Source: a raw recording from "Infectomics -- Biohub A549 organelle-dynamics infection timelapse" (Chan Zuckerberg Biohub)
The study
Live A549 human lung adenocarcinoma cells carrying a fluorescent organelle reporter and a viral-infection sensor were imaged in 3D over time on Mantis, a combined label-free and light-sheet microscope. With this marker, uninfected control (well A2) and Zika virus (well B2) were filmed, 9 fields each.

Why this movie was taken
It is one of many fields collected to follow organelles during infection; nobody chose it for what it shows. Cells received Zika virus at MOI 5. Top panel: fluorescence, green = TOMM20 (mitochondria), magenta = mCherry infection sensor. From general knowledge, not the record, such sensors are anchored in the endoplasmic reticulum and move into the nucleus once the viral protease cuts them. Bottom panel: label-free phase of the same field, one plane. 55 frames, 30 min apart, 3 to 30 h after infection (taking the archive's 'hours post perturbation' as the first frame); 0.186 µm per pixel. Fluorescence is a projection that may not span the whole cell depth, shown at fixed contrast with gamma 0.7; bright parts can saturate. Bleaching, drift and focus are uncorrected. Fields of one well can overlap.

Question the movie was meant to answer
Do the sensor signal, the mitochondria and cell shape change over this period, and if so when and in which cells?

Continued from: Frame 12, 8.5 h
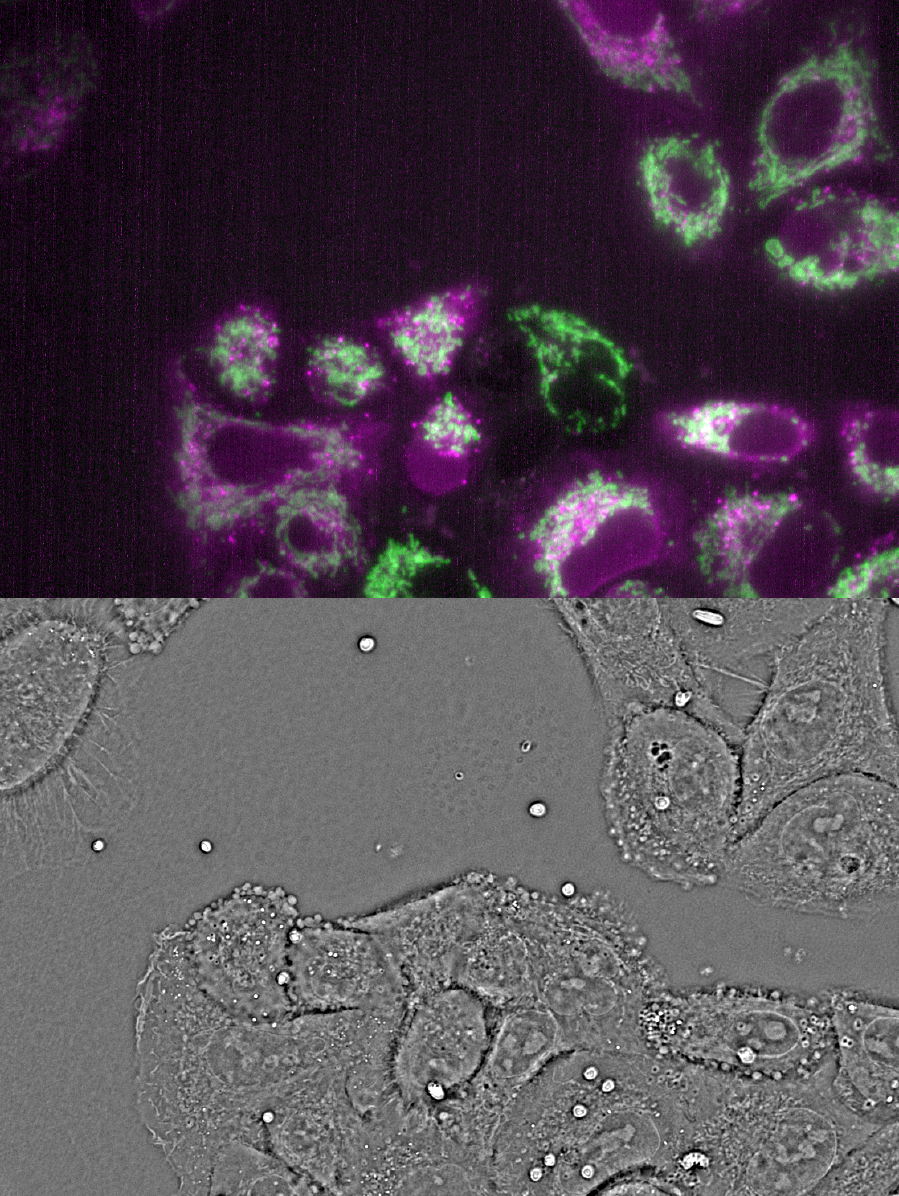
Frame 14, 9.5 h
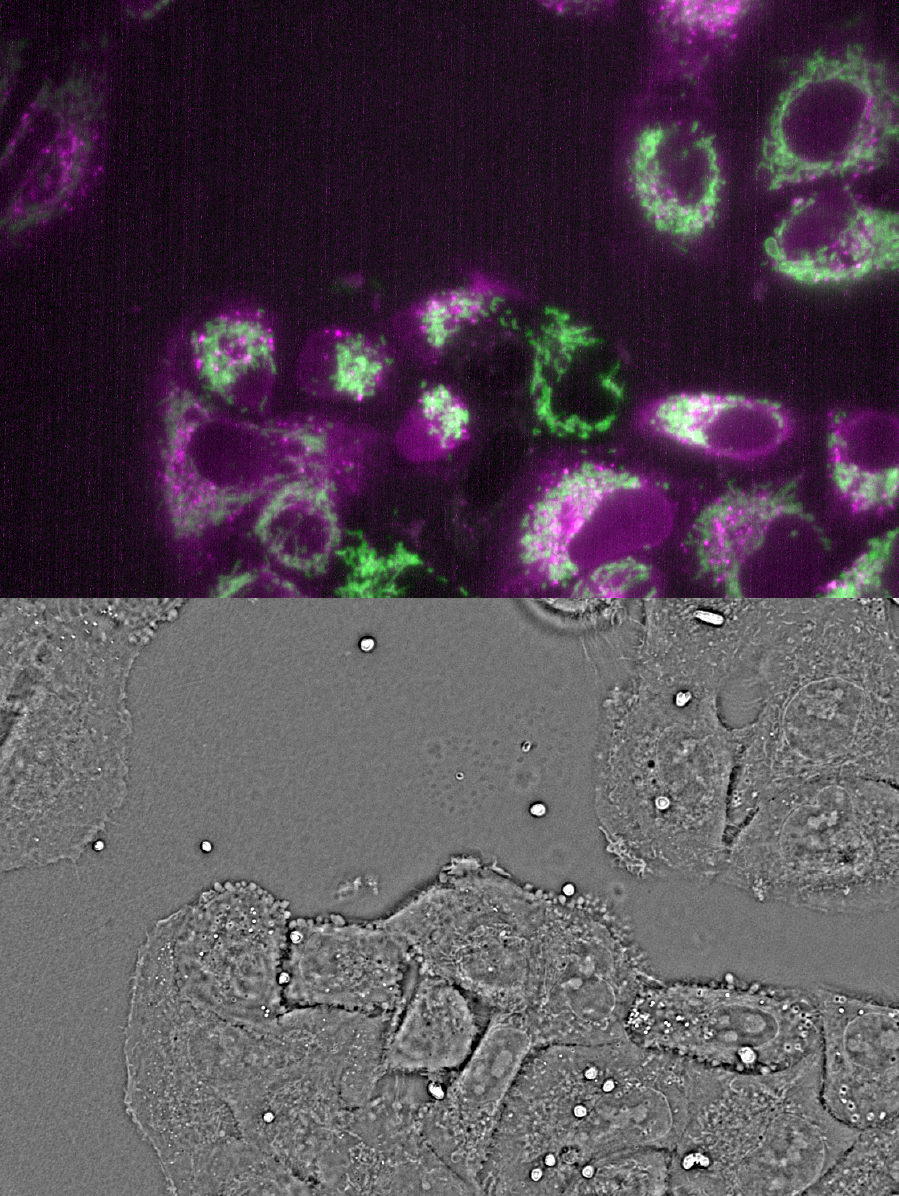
The long-standing diffuse cell may be starting a protease response: its nuclear sensor, level until about 7.5 h, creeps upward and is now about 40% above its early value. In another flavivirus, an ER-anchored reporter of this kind began entering nuclei at about 8 h (PMC9640912), so the timing fits, though thickness could still contribute. The first lower daughter's nucleus also brightens, but that cell keeps changing shape.

The upper-left cell draws in further by 9.0 h, still tethered by retraction fibres, and is then only a fraction of its former size with a small mitochondrial ring. By 9.5 h it has flattened, and a new dark boundary separates it from a body at the field's edge where one continuous cell lay at 8.0 h. Division is therefore the likelier reading, although no furrow is visible and part of the cell lies outside the field.

In the upper island, the oval cell's dark, vacuole-like bodies dwindle to one or two, its beaded edge flattens, and its TOMM20-labelled mitochondrial ring opens on one side. Rapid shrinkage fits macropinosomes better than progressive viral vacuolation. One ring-shaped mitochondrion persists in its lower neighbour, a local change without wider network collapse.

In the second pair of daughters, diffuse sensor now lies beside compact mitochondrial clusters, probably over re-forming interphase nuclei; mitotic carry-over could explain it.

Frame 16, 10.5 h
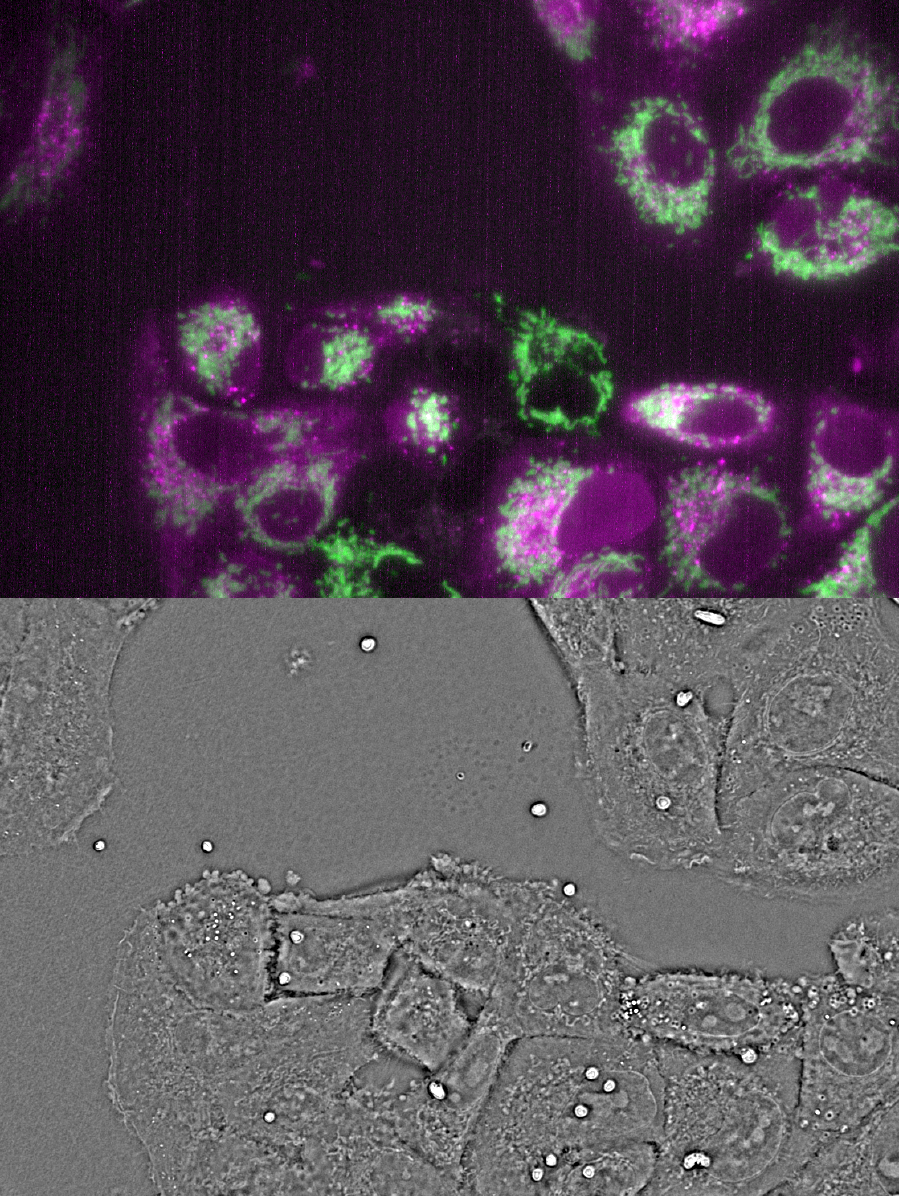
Viral protease activity is becoming plausible in a few nuclei while the cells keep moving. The long-standing diffuse cell's nucleus brightens at both steps and now holds nearly twice its early sensor signal, as its bean-shaped outline stays sharp and the cell stays flat. The upper island's lower cell also gains nuclear sensor, from a low start. Their flat shape argues against simple thickening, and a rise shared by separate cells is what spreading viral translation would give.

In the first daughter pair, the lower cell no longer shows a separate sensor-filled nucleus; its compact TOMM20-labelled mitochondria probably lie over it after rotation, so the loss says little about cleavage. Its upper sister loses the sensor-bearing protrusion at its ruffled edge by 10.5 h and draws its mitochondria into a smaller cluster toward the second daughter pair, probably reversing polarity.

The elongated cell beside the sensor-poor cell now has rounded mitochondria and sensor puncta around most of its nucleus, whose own signal is only slightly above its early level. Fission or swelling is possible. The sensor-poor cell closes its ring while keeping tubules. The oval cell's dark bodies return as a cluster at 10.0 h and shrink again.

At the top of the upper island, a raised, fibre-tethered cell edge flattens by 10.0 h as a cell spreads into view, perhaps after mitosis, though no division is seen.

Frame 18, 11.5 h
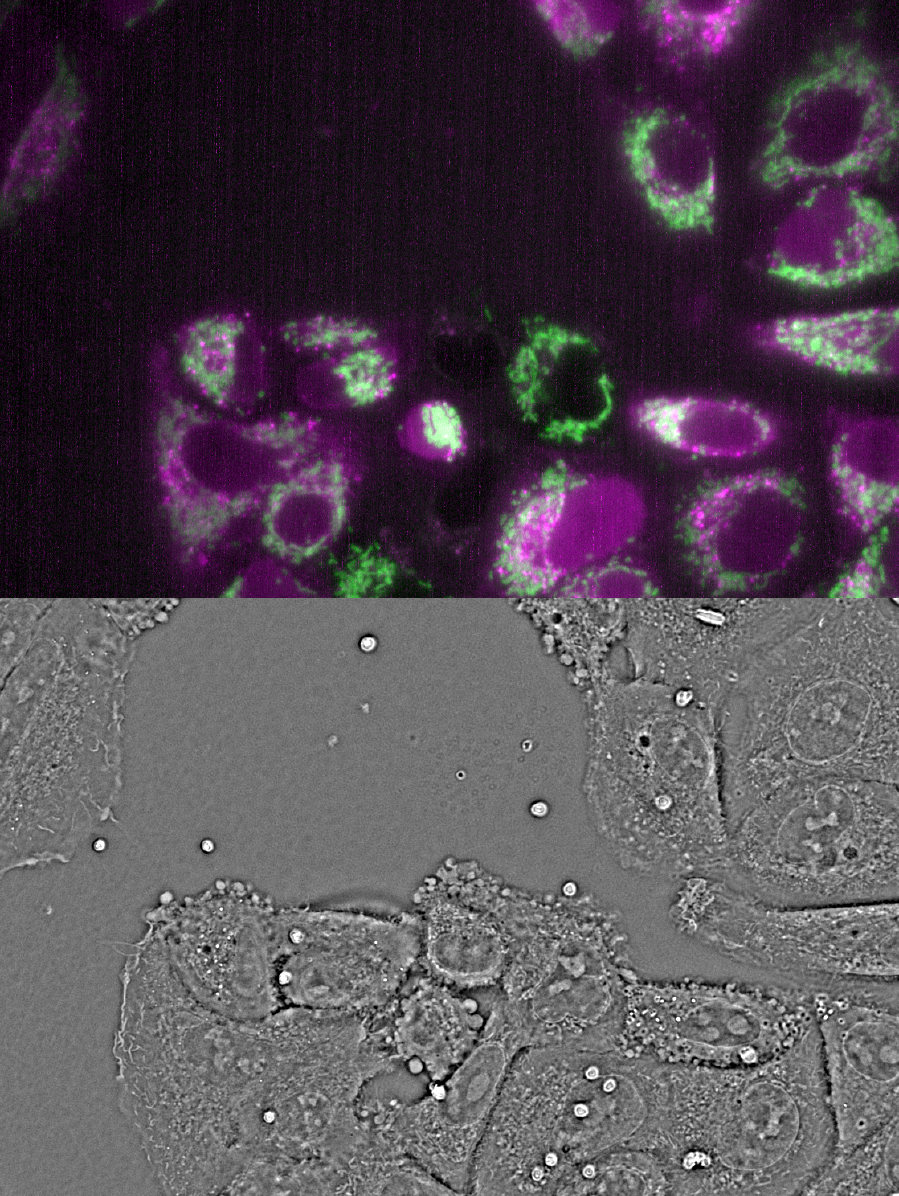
Nuclei in both islands are now filling with sensor, the first convincing sign of viral protease activity. The long-standing diffuse cell leads: its nucleus gains about 30% within this hour and holds more than twice its early signal. In the upper island, the lower cell's nucleus fills progressively by 11.5 h, as TOMM20-labelled mitochondria clear from over it and settle along its lower and far sides. The elongated cell's nucleus, creeping up since about 9 h, also brightens without any obvious rounding. Cleaved mCherry entering the nucleus would explain all three, and a dengue reporter of similar design starts near 8 h and is half-maximal near 14 h (PMC9640912). Nuclear outlines sharpen in phase, so a focus shift may add to single steps, but not to the whole trend.

The first division's lower daughter contracts abruptly after 11.0 h into a blebbing body with tightly packed mitochondria and sensor beside them. That brightening is weaker evidence, because contraction concentrates signal, and the cell could be stressed, dying or reversibly contracting.

Between the islands, a cell migrates in behind a ruffled leading edge with its mitochondria trailing, so motility continues.

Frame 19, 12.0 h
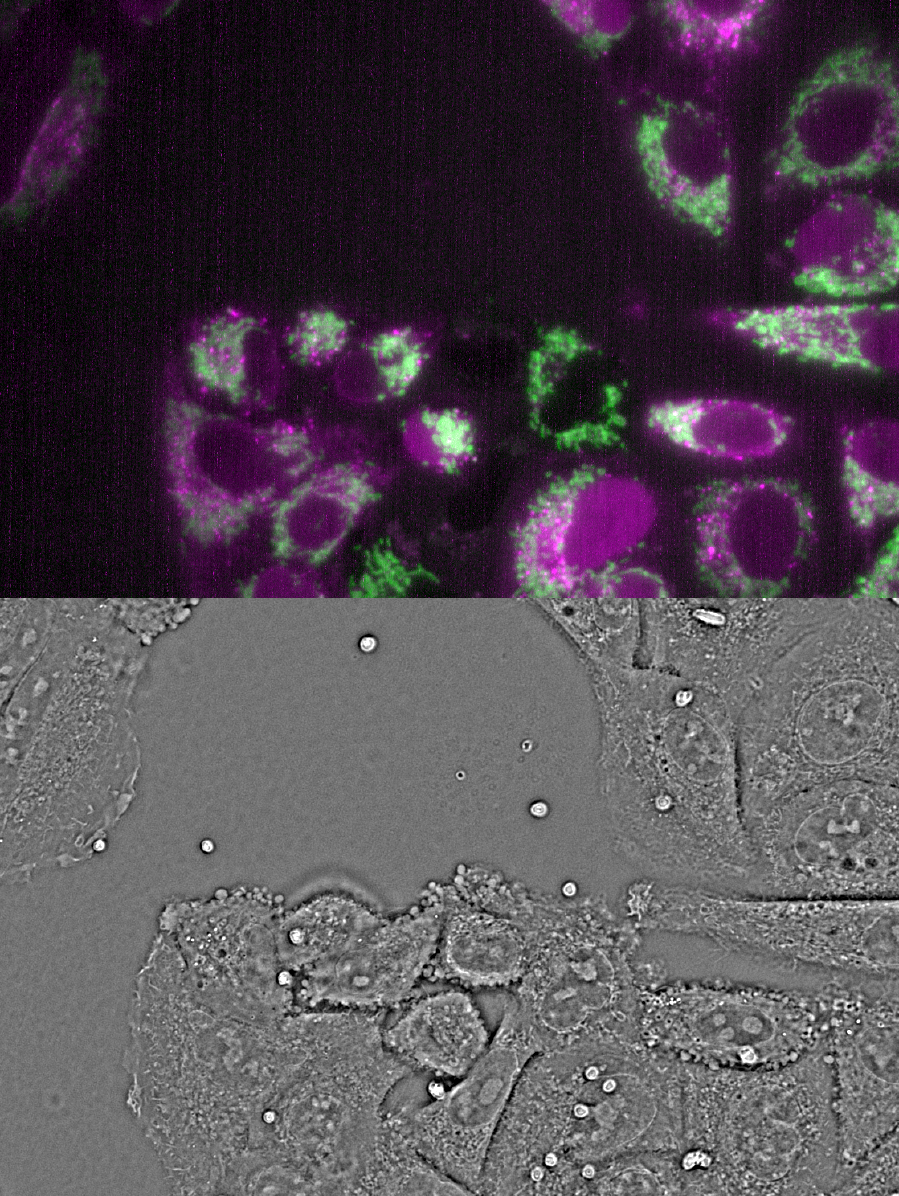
The first division's lower daughter is recovering from its abrupt contraction, so that episode was reversible rather than early death. By 12.0 h its large blebs have mostly gone, its outline is broader and more angular, and its packed TOMM20-labelled mitochondria have loosened into a granular cluster. Diffuse sensor stays beside them, but still without a clear gain.

The three nuclei flagged at 11.5 h, in the long-standing diffuse cell, the elongated cell and the lower cell of the upper island, keep their sensor signal and edge slightly higher. Persistence supports cleaved mCherry, although one further frame cannot by itself exclude a focus or thickness effect. A flat cell at the lower island's left, whose nucleus has been dark throughout, also gains a faint nuclear signal.

At the lower island's free edge, two closely packed cells draw apart, one bulging outward as a dome, and their mitochondrial clusters separate; this looks like rearrangement rather than a new division.

The sensor-poor cell's long perinuclear tubule becomes short clumps, through fission or retraction. With no usable sensor there, and tubules surviving in another sensor-poor cell nearby, this cannot be assigned to virus.

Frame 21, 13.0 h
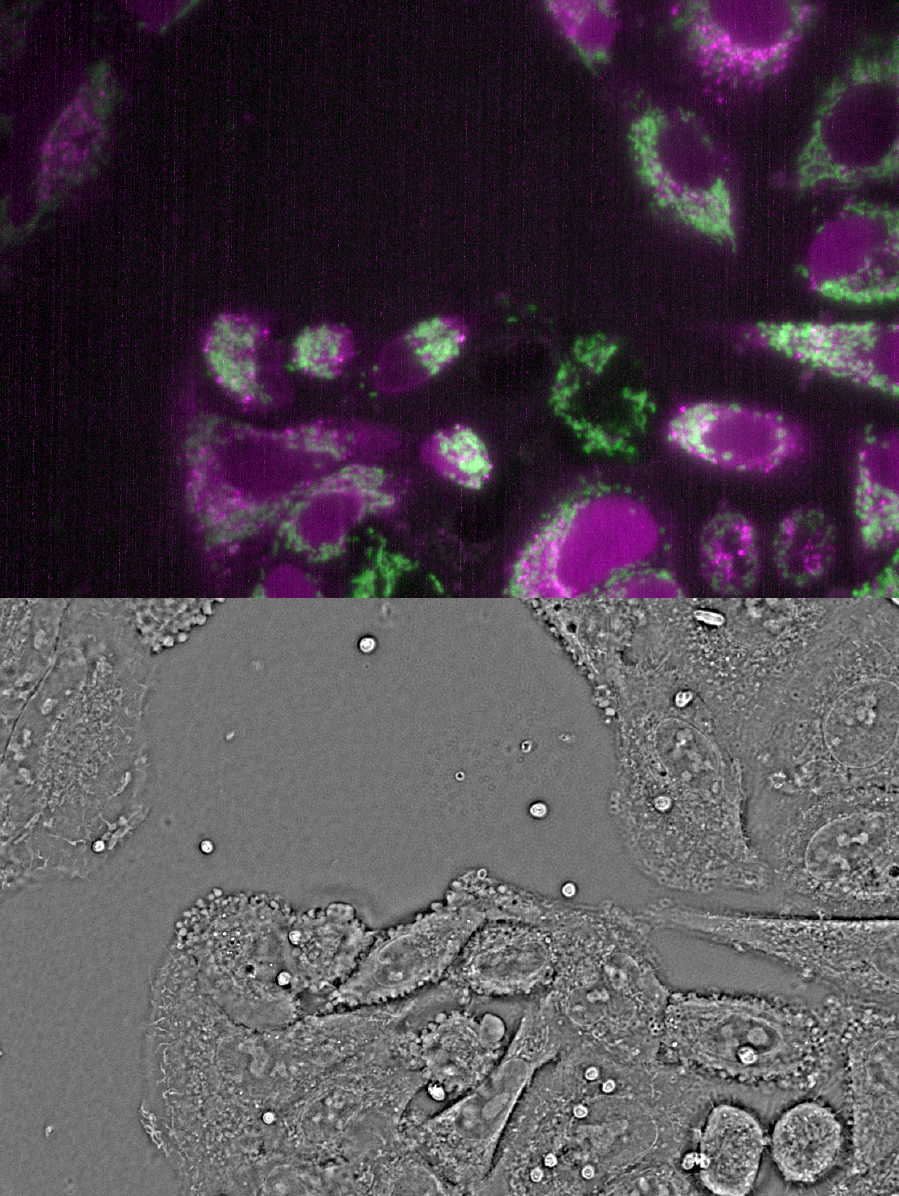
A third cell has gone through mitosis, beside the long-standing diffuse cell: flat at 12.0 h, it is a sphere by 12.5 h and two rounded daughters by 13.0 h. Host division therefore continues 13 h after virus addition. This cell had just gained faint diffuse sensor over its nucleus; that signal largely disappears at rounding, leaving puncta and short TOMM20-labelled mitochondria spread around the cell and then shared between the daughters. Nuclear envelope breakdown probably dispersed soluble mCherry, though rounding may also lift signal out of the imaged depth. Whether it refills the daughter nuclei will test the carry-over explanation.

The first division's lower daughter blebs again, with one large bleb by 13.0 h, so its recovery at 12.0 h was only temporary. Its mitochondria stay packed and its sensor does not rise, leaving repeated contractility or stress possible.

The sensor response keeps spreading. The long-standing diffuse cell, the elongated cell and the lower cell of the upper island all brighten further, and two flat cells at the lower island's left, one dark-nucleated until 11.5 h, now show nuclear sensor too. Different start times in neighbours fit uneven viral uptake or replication. The sensor-poor cell's mitochondria remain in short clumps.

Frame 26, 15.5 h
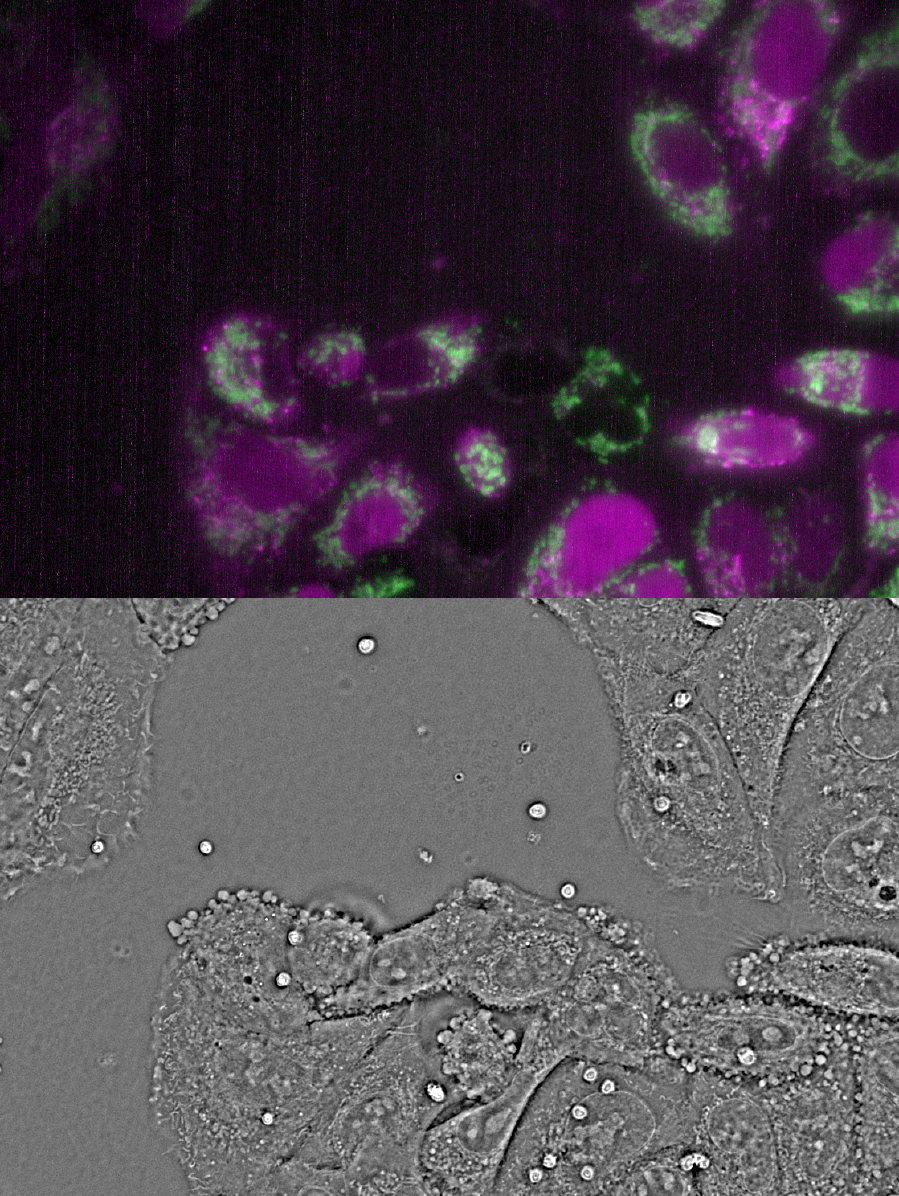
The third division has produced two interphase daughters whose nuclei regain diffuse sensor. They flatten by 13.5 h, already with about the parent's faint nuclear signal, and by 14.0 h mitochondria stretch around both nuclei. This supports re-import of soluble mCherry after mitosis. By 15.5 h one daughter clearly exceeds the parent's level, so cleavage probably continues there, while its sister stays near it.

The elongated cell's sensor-filled nucleus brightens further, while TOMM20 and sensor signal pack progressively into a compact mass at one nuclear pole. In other Zika-infected A549 cells, replication vesicles gather on one side of the nucleus, at the microtubule-organising centre (PMC13288479), so infection is plausible, but ordinary centrosomal clustering or contraction could look alike. In the left of the lower island, two flat cells' nuclei brighten, one of them as its mitochondria encircle it. At the top of the upper island a sensor-rich cell moves into view with its nucleus already filled. The long-standing diffuse nucleus now holds about three times its early signal.

The migrating cell between the islands withdraws its long process after 14.0 h and returns blunt and blebbed. The first lower daughter alternates between smooth and blebbed without lysing, favouring cyclic contractility over rapid death. The sensor-poor cell re-forms tubules by 14.0 h, so its clumping was reversible.

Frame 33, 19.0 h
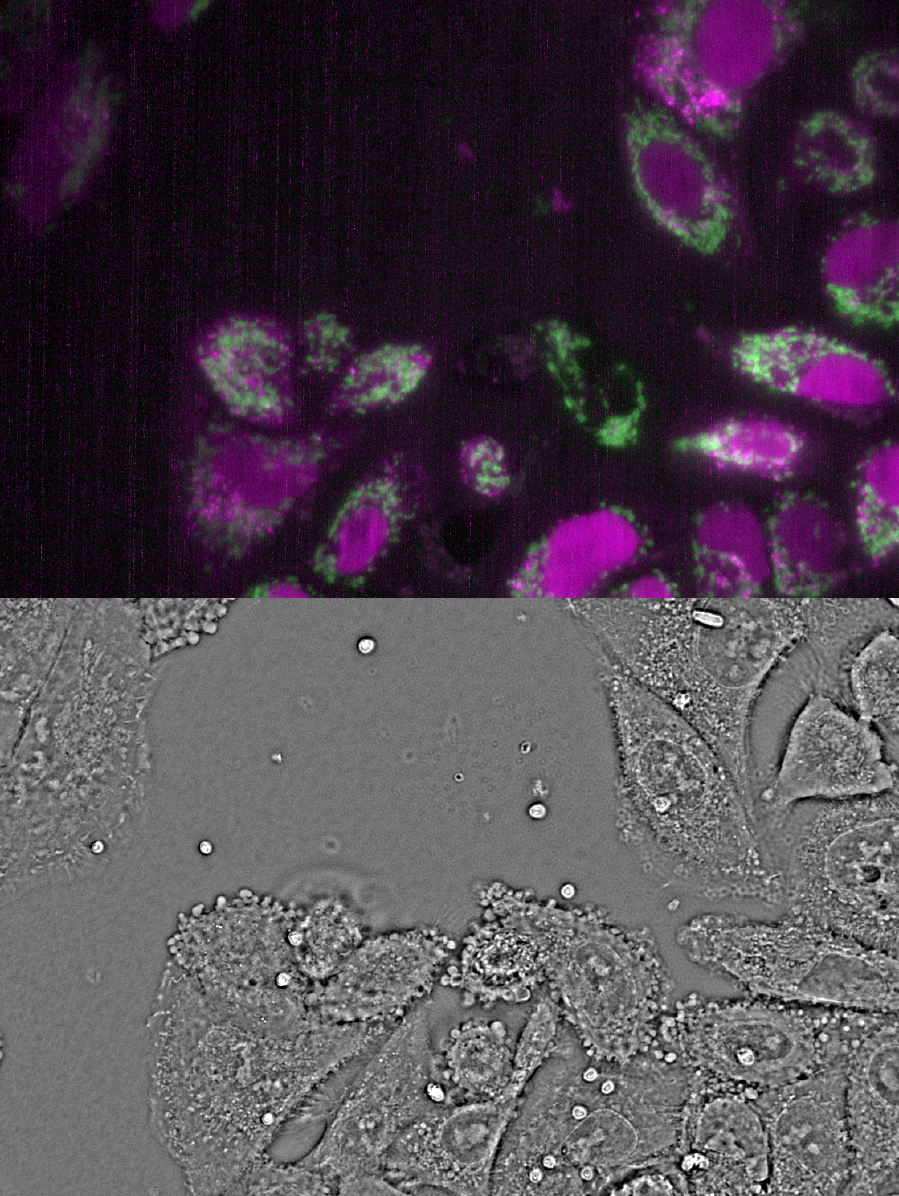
Nuclear sensor rises across both islands while contraction and blebbing spread along the lower island's free edge. The elongated cell, both third-division daughters, the left flat cells and the oval and top cells of the upper island gain roughly a third to three quarters over this interval, and the upper island's lower cell slightly. The migrating cell slides in above the elongated one, and its nucleus, only partly in view before, roughly doubles its signal. So broad a rise in flat and contracted cells alike fits viral cleavage in most reporter-bearing cells better than shape change. The elongated cell's compact polar mass loosens into a tapered extension, weakening my replication-site suggestion.

Left-side cells, including one whose nucleus lay beside its mitochondria until about 17.0 h, become shorter and beaded, with TOMM20-labelled mitochondria massed over the nuclear region. A nearly reporter-free cell collapses between 18.0 and 18.5 h into a granular, blebbing body and stays so at 19.0 h. Early death or virus-induced cytopathology is plausible, but contraction has reversed here before, and this cell cannot report infection.

At the upper island's right margin, a flat cell retracts by 18.5 h and is two smaller bodies, each with its own mitochondrial ring, by 19.0 h, so division most likely continues 19 h after virus addition.

